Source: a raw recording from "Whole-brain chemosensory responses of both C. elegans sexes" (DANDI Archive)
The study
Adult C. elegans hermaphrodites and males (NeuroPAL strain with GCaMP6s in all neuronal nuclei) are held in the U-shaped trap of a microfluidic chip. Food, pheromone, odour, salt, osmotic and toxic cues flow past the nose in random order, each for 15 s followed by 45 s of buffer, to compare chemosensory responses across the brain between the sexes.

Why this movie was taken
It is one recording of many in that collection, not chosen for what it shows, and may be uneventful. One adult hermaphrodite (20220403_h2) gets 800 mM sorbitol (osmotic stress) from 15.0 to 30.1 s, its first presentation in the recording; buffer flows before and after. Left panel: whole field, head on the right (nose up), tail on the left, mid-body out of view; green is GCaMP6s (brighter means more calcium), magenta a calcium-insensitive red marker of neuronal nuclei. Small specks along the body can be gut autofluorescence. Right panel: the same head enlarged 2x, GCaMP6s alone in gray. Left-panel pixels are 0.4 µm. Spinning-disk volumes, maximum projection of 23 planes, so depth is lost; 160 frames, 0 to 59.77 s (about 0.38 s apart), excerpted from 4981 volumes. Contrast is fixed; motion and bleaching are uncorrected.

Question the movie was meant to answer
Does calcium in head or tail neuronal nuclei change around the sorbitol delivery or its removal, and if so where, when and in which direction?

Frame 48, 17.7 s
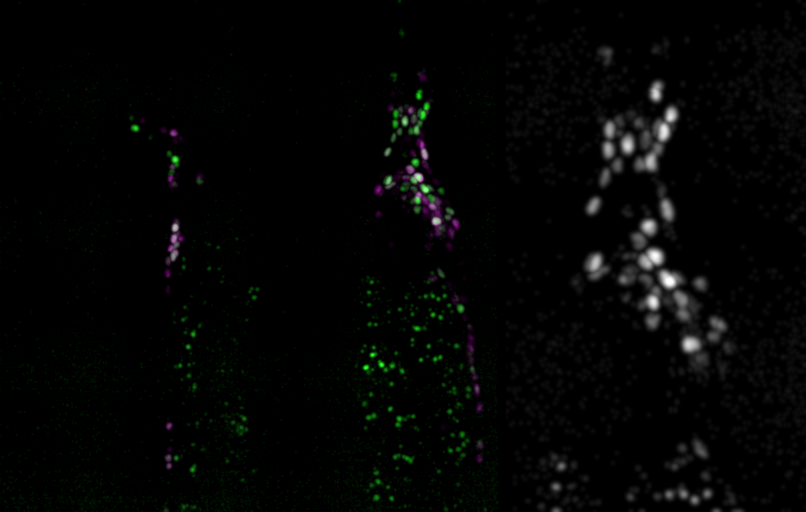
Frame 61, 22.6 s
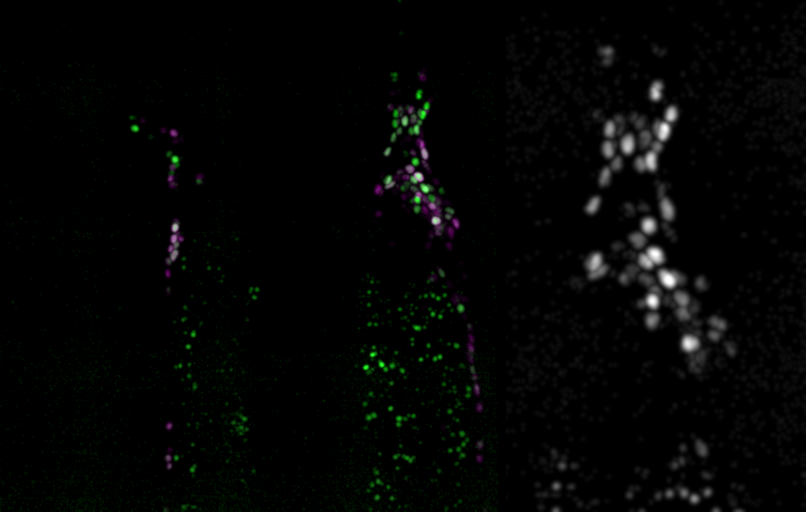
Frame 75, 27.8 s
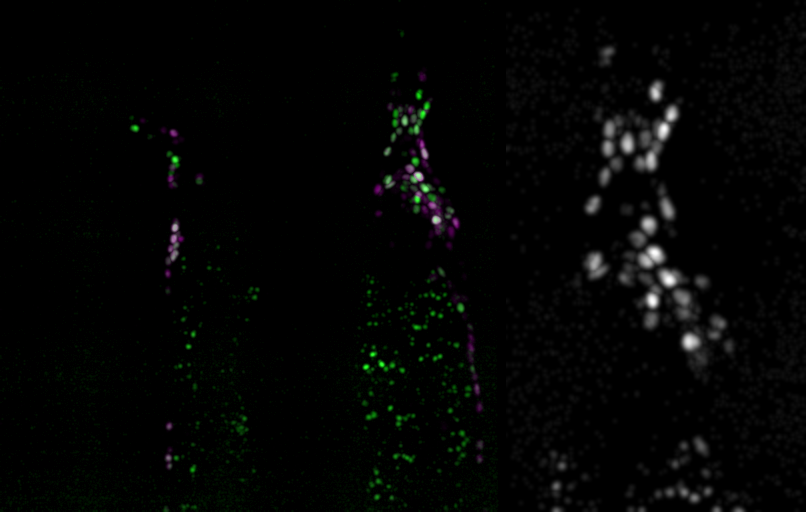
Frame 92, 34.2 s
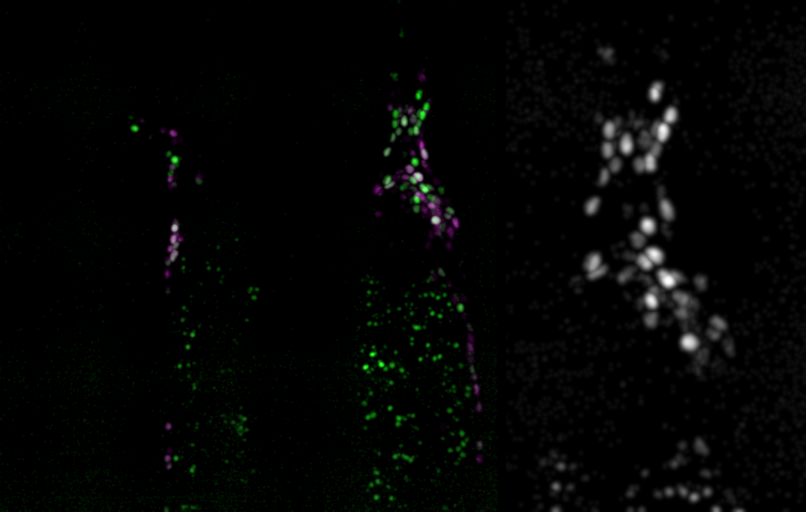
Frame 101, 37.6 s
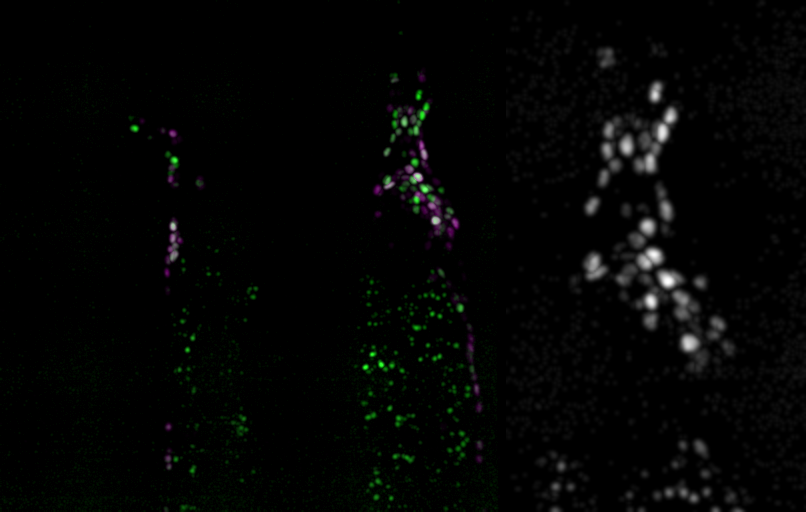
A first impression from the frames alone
Sorbitol reversibly compresses the head along its length, so the cue has a mechanical readout inside a calcium recording. Seen in the measurements behind the notes: the posterior head group creeps toward the nose by about 0.7 µm while the anterior group moves about 0.3 µm. The creep is still increasing at the end of delivery and reverses when buffer returns. Established: hyperosmotic solution draws water from worms. Inference: the trapped head acts as its own osmometer, which would report exposure in each animal even when no neuron visibly answers. Slow muscle contraction or a flow or viscosity effect of sorbitol remain alternatives. The displacement is tiny but time-locked at both ends.

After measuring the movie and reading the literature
Strong osmotic cues shift the worm's head noseward
In three of three trapped worms given strong sorbitol or strong salt at the nose, tissue of the head crept less than a micrometre toward the nose and turned back when buffer returned, while in three worms given buffer, weak salt or food it did not; the cause is untested.

The tests that would name the cause (muscle inhibition, a viscous iso-osmotic solution, repeat presentations, tracking in depth) cannot be run on these files. What can be counted is movement.

A worm whose nose sits in flowing liquid should stay put. Here it almost does. During 15 s of 800 mM sorbitol, 51 of 56 tracked points in the head creep toward the nose and turn back when buffer returns; none of 32 in the tail do. Posterior ganglia move 0.45 µm and the anterior group 0.23 µm. Left free, the fit puts the turns at 15.25 and 29.75 s. The calcium-insensitive red marker gives the same ramp. A 0.1 µm jump at each valve switch, shared with the tail, is a chip artefact.

Two males given 450 mM NaCl do the same, by 0.7 µm (58 of 58 and 57 of 59 points). Buffer (0 of 65), weak salt (2 of 61) and food (7 of 62) worms do not. A flow switch, salt taste or viscosity is therefore a poor explanation; high osmolarity is the likely common property, though six animals with one presentation each give p=0.05 at best. The buffer worm's tail happened to move during its switch, a warning that unprovoked movement exists.

'Compression along the head' does not survive. In the NaCl worms front and back ganglia move together; in the sorbitol worm the shift peaks behind the nerve ring and continues into the body; strain of similar size drifts in controls. The readout is displacement relative to the tail. Nor is the return clean: the sorbitol head drifts past baseline and the NaCl heads stay partly displaced.

The leading cause, untested, is that the nose loses water and turgor and tissue follows. Worms on sorbitol shrink about 15% (PMC12633729), and strong salt shrinks and softens paralysed worms. But the head does not narrow more than controls and nuclei do not brighten. Active contraction stays a strong rival: sedated worms in traps still move to aversive cues.

Could the processing have made it? Maximum projection cannot create an in-plane ramp in both channels and six untouched tails and heads differently, but a tilt of the head in depth could appear as one; in the sorbitol movie brightness change tracks slope across nuclei (r=0.60), in the NaCl movies it does not. No temporal averaging was applied to the main tracks, and the one-minute excerpt hides whether later presentations repeat it.

New, as far as ten searches reach, is a local, second-scale displacement. The record is silent and the paper is unread. Practically, calcium extraction for strong osmotic cues should correct for this motion.

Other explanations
1. Active muscle or pharynx response to osmotic avoidance (0.33). For: sedated worms in a similar trap still move to aversive stimuli; the sorbitol head shortens while widening, as in contraction. Against: sustained smooth ramp that turns near removal; no GCaMP pattern separates hyperosmotic from control movies (nuclei up >15% at onset: 1, 2, 1 against 7, 1, 2), but neurons and muscle were not identified and paralysis status is unknown. Not excluded.
2. Tilt or depth movement of the head, seen foreshortened in the projection (0.07, as a route rather than a cause). For: in the sorbitol movie red brightness change correlates with ramp slope across nuclei (r=0.60), which suggests some depth or overlap change. Against: r=-0.02 and -0.18 in the two NaCl movies, and anterior and posterior ganglia there move together.
3. Viscosity or drag (0.03). Against: dilute NaCl barely changes viscosity (established knowledge) yet has the larger effect.
4. Flow switch, pressure or stage shift (0.03). Explains the small steps shared with the tail; the ramp is missing from the tail and from the buffer head (0/65).
5. Refractive index (0.02). Should be immediate and larger for sorbitol.
6. Calcium brightness biasing position (0.01). Red gives the same ramp.
7. Coincident drift (0.04). The buffer worm's TAIL did move during its switch (10 of 14 tracks in y, 13 of 14 in x), so unprovoked movement timed like this can occur; it is absent from that head, and three of three two-ended head ramps are unlikely by chance.

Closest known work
Nearest: PMC12633729 and its preprint PMC11722301 (passages read): about 15% fall in relative body size immediately on 400 mM sorbitol plates, imaged once a minute. Same: hyperosmotic sorbitol shrinks the worm. Differs: whole body exposed, minute sampling, no internal displacement.
PMC10978802 (passages read): 500 mM NaCl for 1 h reduces size and stiffness, attributed to water loss, in BDM-paralysed animals. Differs: end point after an hour.
PMC9958070 (passages read): sedated worms in a chip trap still move to aversive stimuli, in z or back in the trap. Same: stimulus-linked motion in a trap. Differs: unmeasured nuisance.
PMC9635657 (passages read): high osmolarity lowers turgor and distorts epidermis; concerned with stress genes.
PMC12637446 (opened): the passages found hold nothing relevant.
Urso & Lamitina review on hypertonic shrinkage not readable.
LEFT AS NEW, as far as ten searches reach: a sub-micrometre noseward displacement, with only the nose exposed, turning within about a second or so of each switch.

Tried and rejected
Measurements against the reading, and rejected ideas:
- Compression as the common signature: rejected; NaCl end strain +0.14 and -0.07%; buffer and food drift to +0.54 and +0.60%.
- Fixed nose tip: not seen; foremost specks also move (sorbitol -0.27, NaCl -1.07 and -0.54 µm; single noisy blobs). True tip out of sight.
- Narrowing and nuclear brightening: not found.
- 5 of 56, 0 of 58 and 2 of 59 head tracks in the hyperosmotic movies fail the ramp criterion; 9 of 188 in controls pass it.
- A sliding-window test (head minus tail) found slightly stronger bends off the true onset in two movies (sorbitol -0.045 at -1.9 s against -0.037; one NaCl -0.099 at +2.3 s against -0.084), so that test locates timing only to about 2 s. Onset lag is not resolved.
- My first fit for one NaCl male used 15.0-30.1 s instead of its 15.4-30.5 s and gave 16.6/28.0 s; corrected fit 14.5/30.5 s. That animal slows in the second half (-0.075 to -0.039 µm/s).
- Recovery is incomplete in both NaCl animals by 60 s; one has an unexplained 0.2 µm jump near 41 s (plots).
- Recovery rate: equal to onset in sorbitol, slower in NaCl; no common rule.
- One GCaMP ratio of 45 from a near-zero baseline was disregarded.

